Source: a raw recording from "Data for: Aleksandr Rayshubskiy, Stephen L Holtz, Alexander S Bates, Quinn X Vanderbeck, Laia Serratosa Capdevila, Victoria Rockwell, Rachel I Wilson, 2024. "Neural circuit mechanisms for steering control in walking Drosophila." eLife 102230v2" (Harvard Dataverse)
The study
The paper concerns steering control in walking Drosophila. This part of the deposit holds 177 two-photon trials of the central complex from four experimental and four control flies. File names suggest pump puffs (presumably ATP) meant to activate P-EN1 neurons through the channel P2X2 while E-PG compass neurons are imaged; controls lack the P-EN1 driver. All of this is inferred.

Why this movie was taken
It is one trial of many, experimental fly 23, trial 22, not chosen for what it shows. Top: green is channel 1 (inferred GCaMP6f in E-PG neurons), magenta the red detector (source unknown). Bottom: green dF/F of the same field, black-red-yellow-white for 0 to 1.9, relative to each pixel's 20th percentile. There are 250 frames, 0.2421 s apart, covering 60.5 s. Inferred puffs at 3.4, 6.2, 6.4, 16.7 and 25.0 s; substance, dose and site unrecorded. Each frame averages 3 volumes of 16 planes (nominal 5 µm step), so depths overlap. Images are smoothed, without motion correction, so brain movement can also alter dF/F. Neuropil, orientation and scale are unknown; walking is not shown.

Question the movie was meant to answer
Does the green signal change in level or position during the trial, and does any change relate to the puff times?

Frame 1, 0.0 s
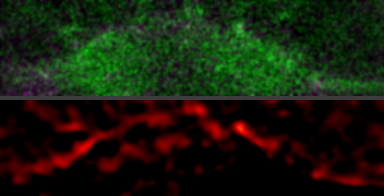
The E-PG neurons of the central complex are probably supplying the GCaMP signal here, which reports calcium as a proxy for their activity. From other work, these compass neurons tile the ellipsoid body with their dendrites and hold a single bump of activity there that tracks heading, while their axons run to the protocerebral bridge and the gall [PMC5440168]. P-EN1 neurons receive a copy of the bump in the bridge, combine it with turning signals and project back to the ellipsoid body offset by about one wedge, so unequal left and right P-EN1 drive rotates the bump. If the puffs deliver ATP, they should open P2X2 in P-EN1 cells and test whether forcing that loop shifts the compass.

No puff has yet occurred, so this is baseline. GCaMP fluorescence fills a broad arch with two stronger flanks around a dimmer centre. This is most likely the upper part of the ellipsoid body, its lower part cut off by the edge of the field: other flies of this dataset show a ring with a dark hole in the same view. Resting fluorescence mixes indicator abundance with activity, so the flanks need not be bumps. Modest dF/F runs in thin strips along the arch's outer margin while much of its interior stays low; that edge pattern fits a slightly displaced brain better than a compact compass bump.

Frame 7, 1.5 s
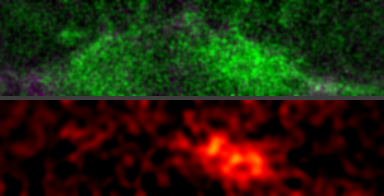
A subset of E-PG neurons appears to become active on its own, almost 2 s before the first puff, so neither the puff nor P2X2 can be the cause. GCaMP rises across a compact patch inside one flank, the one that continues into a thin lateral strand, with dF/F reaching roughly 0.6 to 1. Most of the rise comes in the last quarter second, after weak, unsteady signal there. Such a jump is within the reach of GCaMP6f if the cells fired a burst, perhaps because the fly turned or recurrent excitation built up locally.

The opposite flank does not brighten with it. A heading bump in the bridge should have a partner peak on the other side, whereas in the ellipsoid body there is only one, so the lone patch fits the ellipsoid-body reading. The earlier strips along the margin fade by 1.0 s as the brain settles back. Movement explains this interior, one-sided rise poorly, but the peak is a single frame so far.

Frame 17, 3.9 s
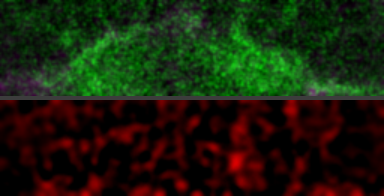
The E-PG subset completes a strong burst and falls quiet, with almost all of this before any puff. GCaMP in the patch climbs to about 1.8 dF/F near 2.2 s, slips to roughly 1 by 2.7 s, lingers there until 3.2 s, then returns to near baseline by 3.9 s. Lasting over 2 s in one place, it now looks like real calcium activity rather than the single-frame peak I was wary of. The lateral strand brightens alongside the patch, so it probably carries neurites of the same active cells. GCaMP6f usually decays within a few tenths of a second, so the slow middle phase suggests firing tapered off.

The decline was under way before the 3.4 s puff. The final drop spans it, so P2X2-driven inhibition through the network can be neither credited nor excluded. No rise follows within 0.5 s. Nor does a comparable patch appear elsewhere: a compass bump either left the imaged region or collapsed.

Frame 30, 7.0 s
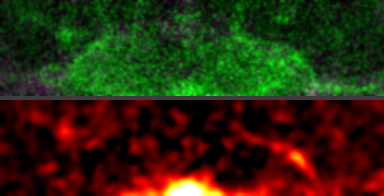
The E-PG network stays almost quiet after the 3.4 s puff, with only a faint rise at the cut edge about 1 s later, then a new focus of calcium appears just after the paired puffs at 6.2 and 6.4 s. GCaMP is still at baseline at 6.1 s, but by 6.6 s it has risen to roughly 1.3 dF/F between the two flanks, at the cut edge of the field, and by 7.0 s it exceeds 1.9 and spreads sideways. In an ellipsoid body cut across its lower half, this would be the upper rim of activity in the lower wedges, a different place from the earlier burst. If P2X2 fired P-EN1 cells, their excitation could have raised a bump at a new angle; in other work, driving P-ENs raises calcium in E-PG cells [PMC5440168].

A spontaneous bump returning is also possible, given the burst before any puff. Sideways movement is a poor explanation: the arch shifts by barely 1% of the field's height over this rise. At 7.0 s a thin strip also lights the outer margin of the previously active flank, and the lateral strand brightens with it, so neurites of the same active cells may run there, though a change in depth remains possible. The timing suggests a puff effect but does not establish one.

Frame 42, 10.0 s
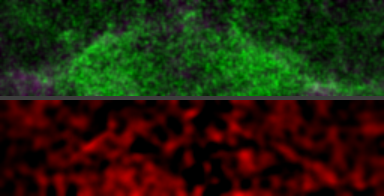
The E-PG focus between the flanks is fading about 3 s after the paired puffs, so if P2X2 drove it, the effect was transient. GCaMP there stays above 1.8 dF/F at 7.5 s, falls to about 1.4 by 8.0 s, is weak by 9.5 s and is near background by 10.0 s. The remaining signal lies slightly nearer the previously active flank. This could be a weak bump rotating, but most of the focus may lie beyond the cut edge, so its true path is unknown. Fading over about 2 s is slower than GCaMP6f decay alone and again suggests tapering firing.

The flank's margin strip and the lateral strand peak together near 7.5 s and fade with the focus, while the arch shifts by no more than about 2% of the field's height. That shared time course favours calcium in neurites of the same E-PG group over displaced tissue, though a tilt in depth could still contribute. The flank's outline probably looks rounder because the strip along it brightened. By 10.0 s no compact bump is visible, and the slight, diffuse signal in the opposite flank is too weak to call its successor.

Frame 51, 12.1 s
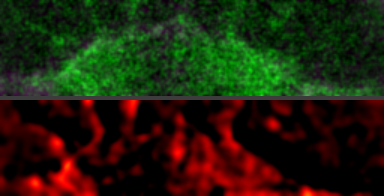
The E-PG network stays near baseline until about 11.4 s, with only faint, unsteady GCaMP along the cut edge, strongest at about 10.5 s, so the activity that followed the paired puffs leaves no sustained bump in view. The change at 12.1 s is mostly brain movement. The whole arch first slides toward the cut edge from 11.7 s, by about 8% of the field's height at 11.9 s, then swings toward the opposite flank. As it does, dF/F rises to roughly 1 on that flank's outer margin and more weakly on the inner part of the previously active flank, while tissue just outside the latter goes dark. Thin processes beyond the arch light up too, as expected if they moved onto pixels with a dim baseline.

A little calcium may be mixed in: once the displacement is allowed for, the interior of the previously active flank remains slightly above its quiet level. E-PG cells there may be starting to fire again, but the rise is small. More than 5 s after the last puff, direct P2X2 drive is an unlikely cause.

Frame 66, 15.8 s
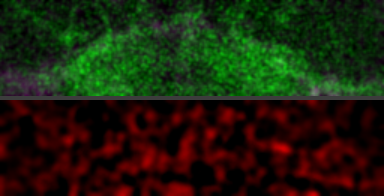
The E-PG network returns to baseline after the displacement, then shows a brief focus of calcium at the cut edge between the flanks with no puff near it. By 12.6 s the arch is back near its earlier position and most of the dF/F pattern has gone, apart from a thin strip on the opposite flank's margin, so movement explains most of the 12.1 s change. Weak signal inside the previously active flank fades by about 13.4 s; the renewed firing I suggested there did not develop.

At 15.1 s GCaMP between the flanks reaches roughly 1 dF/F, then falls close to background by 15.8 s. No margin strip accompanies it, so a short E-PG burst is plausible, perhaps part of a bump mostly out of view, though tissue slipping across the edge could look similar. It lies about where the focus after the paired puffs appeared, but almost 9 s after them and before the 16.7 s puff. Weaker and briefer, it still shows that signal can rise here without a puff, which weakens the case for P2X2 driving the earlier one.

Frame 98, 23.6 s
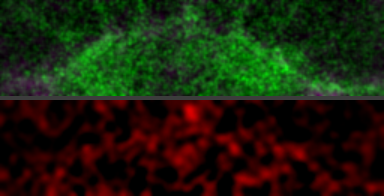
The E-PG population answers the 16.7 s puff weakly at most, with a small focus at the cut edge between the flanks, where the stronger one followed the paired puffs. GCaMP there is near its flicker level at 16.8 s, reaches about 1.1 dF/F at 17.3 s and about 1.4 at 17.5 s, and falls to roughly 0.8 by 17.8 s. The latency is much the same as before, about half a second, and a faint strip again lights the outer margin of the previously active flank while the arch hardly moves. The margin and the focus brightening together suggests a weaker version of the same E-PG response.

The rise is little larger than the one at 15.1 s, which had no puff, so this could also be chance. A faint signal at the edge then lingers until about 20.6 s and is gone by 21.1 s, and the network is quiet by 23.6 s. This could be the rim of a bump drifting mostly out of view.

If P2X2 drove both responses, the smaller size could reflect a weaker dose, receptor desensitization, or a bump lying further beyond the field.

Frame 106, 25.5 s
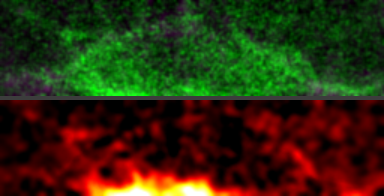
A large group of E-PG neurons appears to switch on within about half a second of the 25.0 s puff, the clearest puff-timed response so far. GCaMP stays at flickering baseline through 24.8 s. By 25.3 s it reaches roughly 1 to 1.3 dF/F along the cut edge, and by 25.5 s it exceeds 1.9 from the base of the opposite flank to near the midline. Two maxima lie within that band, so this is broader than a single compact focus. It overlaps the region that responded to the paired puffs and, weakly, after the 16.7 s puff, with similar latency. P2X2-driven P-EN1 firing could recruit E-PG cells this fast, and broad drive might outrun the inhibition that normally keeps the bump narrow.

The brain does twitch, by about 3% of the field's height at 25.3 s, but toward the cut edge, which pushes tissue out of view, and it is back by 25.5 s while the signal keeps rising. Sideways movement therefore does not explain the band, though a depth change is not excluded. The differing sizes of the responses argue against a uniform puff effect.

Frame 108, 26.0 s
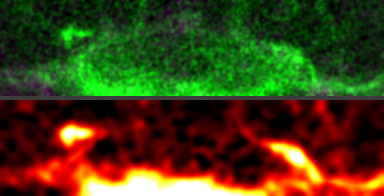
The E-PG response to the 25.0 s puff keeps growing for a full second and spreads into fine processes around the arch. Along the cut edge, GCaMP above 1.9 dF/F extends from the base of the opposite flank past the midline toward the previously active flank, while most of the arch's interior stays near baseline. P2X2-driven P-EN1 firing is probably recruiting E-PG cells well beyond a normal bump's width, though not throughout the neuropil in view.

The margin strip of the previously active flank climbs from weak to about 1.9, a small process beyond the opposite flank also exceeds 1.9, and the lateral strand brightens to about 0.9 on average, several times its rise in the first burst. All of this happens in place: the arch shifts by no more than about 2% of the field's height, and the red signal barely changes. Structures on opposite sides brightening together fit calcium entering neurites of the active E-PG cells, some perhaps on their way to the gall, better than displaced tissue. The flank's rounder outline is mostly the strip itself lighting up. A depth change could still add to it.

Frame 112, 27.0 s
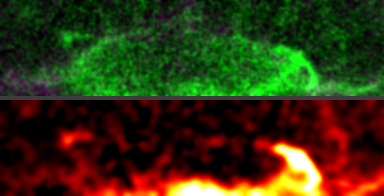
E-PG activity redistributes after the puff, declining at the base of the opposite flank while holding or building in the previously active one. Along the cut edge, GCaMP at the opposite flank peaks near 26.0 s and has lost over two thirds of its rise by 27.0 s, while the edge near the previously active flank peaks at about 26.7 s. That flank's margin strip thickens inward past 1.9 dF/F and joins the edge signal around a dimmer core. The centre of the edge signal moves steadily toward the previously active flank over this second. A heading bump moving through the compass would look like this, and unequal P-EN1 drive through P2X2 could push it that way. The broad starting band may also simply be narrowing as inhibition recovers.

The small process beyond the opposite flank holds above 1.9 until 26.5 s, then drops to about 0.7 by 27.0 s without moving, with the flank on its own side. The lateral strand stays bright with its flank's margin, near its peak at 26.5 s and only slightly lower by 27.0 s. Each process following the nearest part of the ring again favours calcium over a sideways shift, although a tilt in depth could dim one side and brighten the other.

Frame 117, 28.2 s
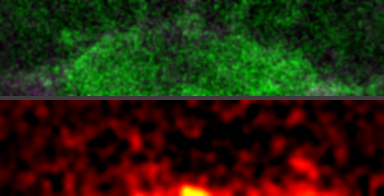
The E-PG response to the 25.0 s puff is subsiding, and the last strong activity sits near the midline instead of passing into the interior of the previously active flank. GCaMP at the cut edge contracts from a broad band above 1.9 dF/F to a small focus of about 1.5 by 28.2 s, roughly in place. A broad recruited group narrowing as P2X2 drive wanes fits this, although a bump whose centre slips below the cut edge would look similar.

Midline edge and flank margin fade over the same interval, each to about a third of its peak by 28.2 s. The margin strip holds up longer, then drops sharply between 27.7 and 27.9 s, and the rounded outline disappears with it. GCaMP6f can decay nearly that fast once firing stops, and the arch moves by only about 2% of the field's height, so quieting of neurites along the rim is the simpler reading, with a small depth change possible. The roughly 3 s time course resembles that after the paired puffs, as expected if the same cells were driven again.

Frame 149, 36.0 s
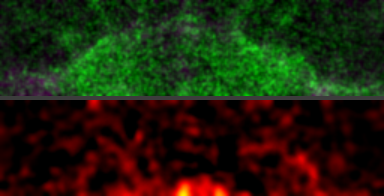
E-PG activity rebounds without a new puff, so the response to the 25.0 s puff did not simply end as my last note implied. GCaMP near the midline dips to roughly 0.9 to 1.1 dF/F at 29.2 to 29.4 s. By 30.9 s it reaches about 1.5 or more in a band extending toward the base of the opposite flank, almost 6 s after the puff. The maximum lies on that side at 32.1 s, is back at the midline by 33.3 s, and by 36.0 s two maxima of about 1 to 1.4 straddle the midline and lean toward the previously active flank.

A compass bump swinging as the fly turns could produce this, with recurrent excitation sustaining it after P2X2 drive wanes, but its path beyond the cut edge is unseen. The processes beside the ring follow the swing: the small one beyond the opposite flank brightens around 30.9 to 32.6 s, and the other flank's margin strip returns from about 34 s as the activity leans that way. The arch shifts by no more than about 2% of the field's height throughout, so movement explains little of this, and calcium in E-PG neurites fits better.

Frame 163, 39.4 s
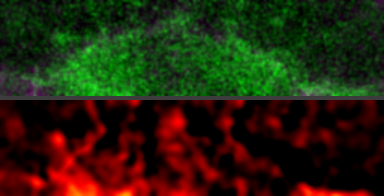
The E-PG network holds on to intermittent activity near the midline until 38.9 s, then the brain shifts and much of the new pattern at 39.4 s is displaced tissue. GCaMP at the cut edge drops from about 1.4 dF/F to roughly 0.8 by 37.2 s, flares to about 1.6 at 38.4 s, and is about 1.2 at 38.9 s in nearly the same place. This could be recurrent excitation keeping the rim of a bump alive, although it is almost 14 s after the last puff, too late to credit P2X2 directly. The strip near the previously active flank's margin fades by 38.9 s.

At 39.1 s the arch slips toward the cut edge, and at 39.4 s the arch, both flanks and the lateral strand have moved together toward the opposite flank, as at 12.1 s. That flank's outer side and the small process beyond it light up, while tissue outside the other flank goes dark. The signal of about 1.3 to 1.4 at the opposite flank's base probably does include calcium: it was already growing at 38.9 s, and it remains raised once the shift is allowed for, which was not so at 12.1 s. The midline focus dims at the same time, so the bump may have swung toward that flank.

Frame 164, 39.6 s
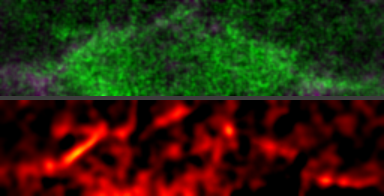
The E-PG network shows no new burst; the activity at the opposite flank's base is weakening while the brain continues to move. After the sideways shift, the arch's outline, the small process beyond the opposite flank and the lateral strand now all move away from the cut edge, with some return toward the previously active flank. The thin strip of about 1.3 dF/F along the opposite flank's outer margin fits bright neuropil sliding over a dim baseline, not a group of E-PG cells switching on.

Signal at that flank's base falls from about 1.3 to 1.4 to roughly 0.8 within a quarter second. Part of that fall is the tissue moving on, but when the displacement is allowed for, the base only drops by about a quarter and stays above its quiet level, at a pace GCaMP6f decay permits. Some E-PG cells there had probably been firing. The movement should also expose tissue from just beyond the edge, yet no strong bump enters, and the midline is dimmer than before the shift. That hints the midline activity has weakened, unless the focal depth changed too.

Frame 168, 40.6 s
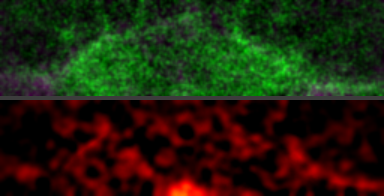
The E-PG network probably still holds a small active group near the midline, which becomes clear as the brain settles. At 39.8 s GCaMP along the cut edge is near background, while strips of about 1.2 dF/F line the outer margins of both flanks and the lateral strand also stands out. Both sides brightening at once fits the arch sitting further from the edge better than two E-PG groups firing. These strips weaken from 40.1 s and are nearly gone by 40.6 s.

The midline focus does the reverse, reappearing at 40.1 s, dipping slightly, then broadening at roughly 1.1 to 1.2 dF/F by 40.6 s, close to its place before the shift. Any weakening I inferred was therefore brief, or a change in depth hid the cells. Recurrent excitation could be sustaining the rim of a bump mostly out of view, but the return of brighter tissue could add to the rise. More than 15 s after the last puff, direct P2X2 drive is unlikely.

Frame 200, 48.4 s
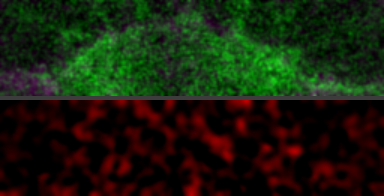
The E-PG network spreads its activity again, lets it run down, rekindles it once, and ends close to baseline without any new puff. By 41.8 s GCaMP near the midline has widened along the cut edge, with a second maximum at the inner base of the opposite flank and a peak of about 1.3 dF/F. Around 42.6 s a weaker, diffuse signal climbs from there into the opposite flank's interior. The edge weakens to roughly 0.8 by 43.2 s and is close to flicker from about 44.2 to 45.7 s. A decline over several seconds is too slow for GCaMP6f decay alone, so firing probably tapered as recurrent excitation failed, or a bump drifted beyond the edge.

At 46.2 s the edge returns to about 1.1 dF/F, again with maxima near the midline and toward the opposite flank, and fades to about 0.9 by 47.1 s and to flicker by 48.4 s. Faint outlines on both flanks at 43.2 and 46.2 s show the arch slightly further from the edge, by about 2% of the field's height. The 46.2 s focus survives once that shift is allowed for, so it is more likely a brief return of the bump's rim than tissue slipping into view, though a depth change could contribute.

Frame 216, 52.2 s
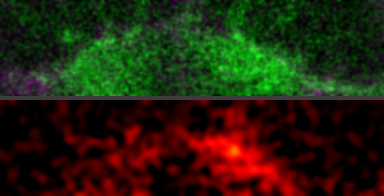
The E-PG network stays quiet for about 3 s, then a group of cells in the previously active flank appears to switch on by itself. GCaMP is still within flicker at 51.5 s, but by 52.2 s dF/F of roughly 0.6 to 0.7, peaking near 0.9, fills an oblique band through the flank's interior, from its upper inner side down toward its base. The flank also brightens in the raw signal without a clear shift in outline or a margin strip, so calcium explains this better than sideways movement, though a depth change remains possible.

More than 27 s after the last puff, direct P2X2 drive is very unlikely. A heading bump re-forming or moving into view is plausible, since this flank also fired before any puff. The lateral strand does not brighten as it did then, and the opposite flank shows only weak, diffuse signal. The thin margin and strand signals at 49.6 s were gone by 50.3 s and probably reflected brief movement.

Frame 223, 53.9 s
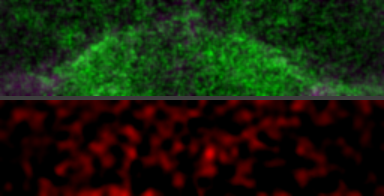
The E-PG group in the previously active flank stops firing soon after it began, so the bump I thought might be re-forming there does not become established. GCaMP still fills the flank's interior at 52.5 s, peaking near 0.8 dF/F, then drops to about 0.5 by 52.7 s and merges with flicker by 53.5 s. A fall over less than a second is close to what GCaMP6f decay allows after a short burst, unlike the slow tapering of the earlier activity. Recurrent excitation may have been too weak to sustain it, or the fly's heading signal moved beyond the field.

At 52.7 s thin signals along the opposite flank's outline and the lateral strand appear together and are gone by 53.0 s, which suggests a brief brain movement. A depth change could therefore have contributed to the fading. A faint patch in the flank at 53.7 s does not last, and the weak signal at the opposite flank's base is too close to flicker to call a successor.

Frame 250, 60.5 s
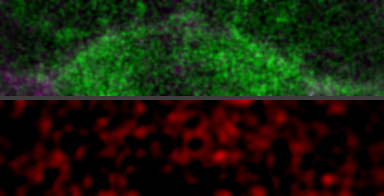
The E-PG network stays quiet to the end of the trial, with no burst in either flank and no focus at the cut edge. Interior GCaMP dF/F forms only small spots that change place between frames, and neither those at 54.9 s nor the ones at 60.5 s persist. Thin lines along the opposite flank and beside the arch at 59.8 to 60.0 s come with another sideways slip of the brain and vanish as it returns, so they are not activity. In other work a heading bump usually survives even when the fly stands still, so the compass has probably not switched off; its bump may lie beyond the field, in the lower part of the ring, or be too weak to resolve here.

Across the trial, E-PG signal clearly changes in level and place, and part of that change follows the puffs. Strong rises followed the 6.2 and 6.4 s pair and the 25.0 s puff within about half a second, and a much weaker one at the same place followed the 16.7 s puff, as P2X2-driven P-EN1 input could produce. The 3.4 s puff drew no clear response, and a strong burst preceded every puff. The arch barely shifted sideways during the two strong responses, so displacement is not their main cause. Comparison with control flies is needed to separate P2X2 drive from pressure and spontaneous activity.

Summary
E-PG neurons carry the fly's heading as a bump of activity. In other work, recurrent excitation and broad inhibition sustain it, and P-EN1 neurons move it during turns. If the puffs delivered ATP to P2X2-expressing P-EN1 cells, they should perturb that loop. The arch in view is probably the upper ellipsoid body, its lower part cut off. Here one flank fired spontaneously from about 1.5 s, peaked near 2.2 s and was quiet by 3.9 s. After the paired puffs, a focus appeared between the flanks at 6.6 s and faded by 10.0 s. Brain movement explains most of the 12.1 s pattern, and a brief focus at 15.1 s had no puff near it. After the 16.7 s puff, a weak focus peaked at 17.5 s. After the 25.0 s puff, a broad band rose by 25.3 s, with the first flank's rim and fine processes beside the ring, shifted toward that flank by 27.0 s and shrank by 28.2 s. Activity rebounded by 30.9 s, waxed and waned, returned last at 46.2 s and was lost by 48.4 s, with another displacement at 39.4 to 39.6 s. The first flank fired weakly at 52.2 s, then quiet followed to 60.5 s.

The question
The movie answers this partly. E-PG signal clearly changes in level and place: compare 2.2 s (one flank), 7.0 s (between the flanks), 27.0 s (near the midline and one flank's rim) and 60.5 s (near baseline). Strong rises began within about half a second of the paired and 25.0 s puffs, in the same region, while the arch moved by at most about 3% of the field's height. The rise after 16.7 s was no bigger than some without a puff, and 3.4 s drew none that is clear. Taken together, the edge signal rose more after puffs than after about 99% of time-shifted puff trains, though two events carry that result. Activity at 1.5, 15.1 and 52.2 s had no puff just before it. Among the other trials checked, two experimental flies also rose after puffs more than at random times, a trial of this fly without puffs stayed quiet, and of two control flies one did not respond and the other made large bumps no more often after puffs than chance. That favours P2X2 drive over pressure alone, but with one trial per fly it is not proof.

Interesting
First, after the 25.0 s puff, activity rebounded and persisted near the midline for almost 20 s. Recurrent excitation may hold a perturbed bump, or the fly may simply have been turning. Confidence is low to moderate; image the whole ring with walking recorded, and compare controls.

Second, the first flank's outer rim and the lateral strand brighten with the edge signal, after both strong responses and weakly otherwise, but not with firing in the flank's interior. In a control fly they also follow the bump in the lower ring, so they probably carry neurites of E-PG cells whose wedges lie mostly out of view, some perhaps bound for the gall. Confidence is moderate, since a tilt in depth could add to it; test with sparse labelling of single E-PG neurons.

Third, from 26.0 to 27.0 s the activity drifted from the opposite flank's base toward the first flank, with the processes on each side fading and brightening to match. Unequal P-EN1 drive could push the bump this way, or a broad response may have decayed unevenly. Confidence is low; repeat with one-sided P-EN1 activation and single-plane, motion-corrected imaging.

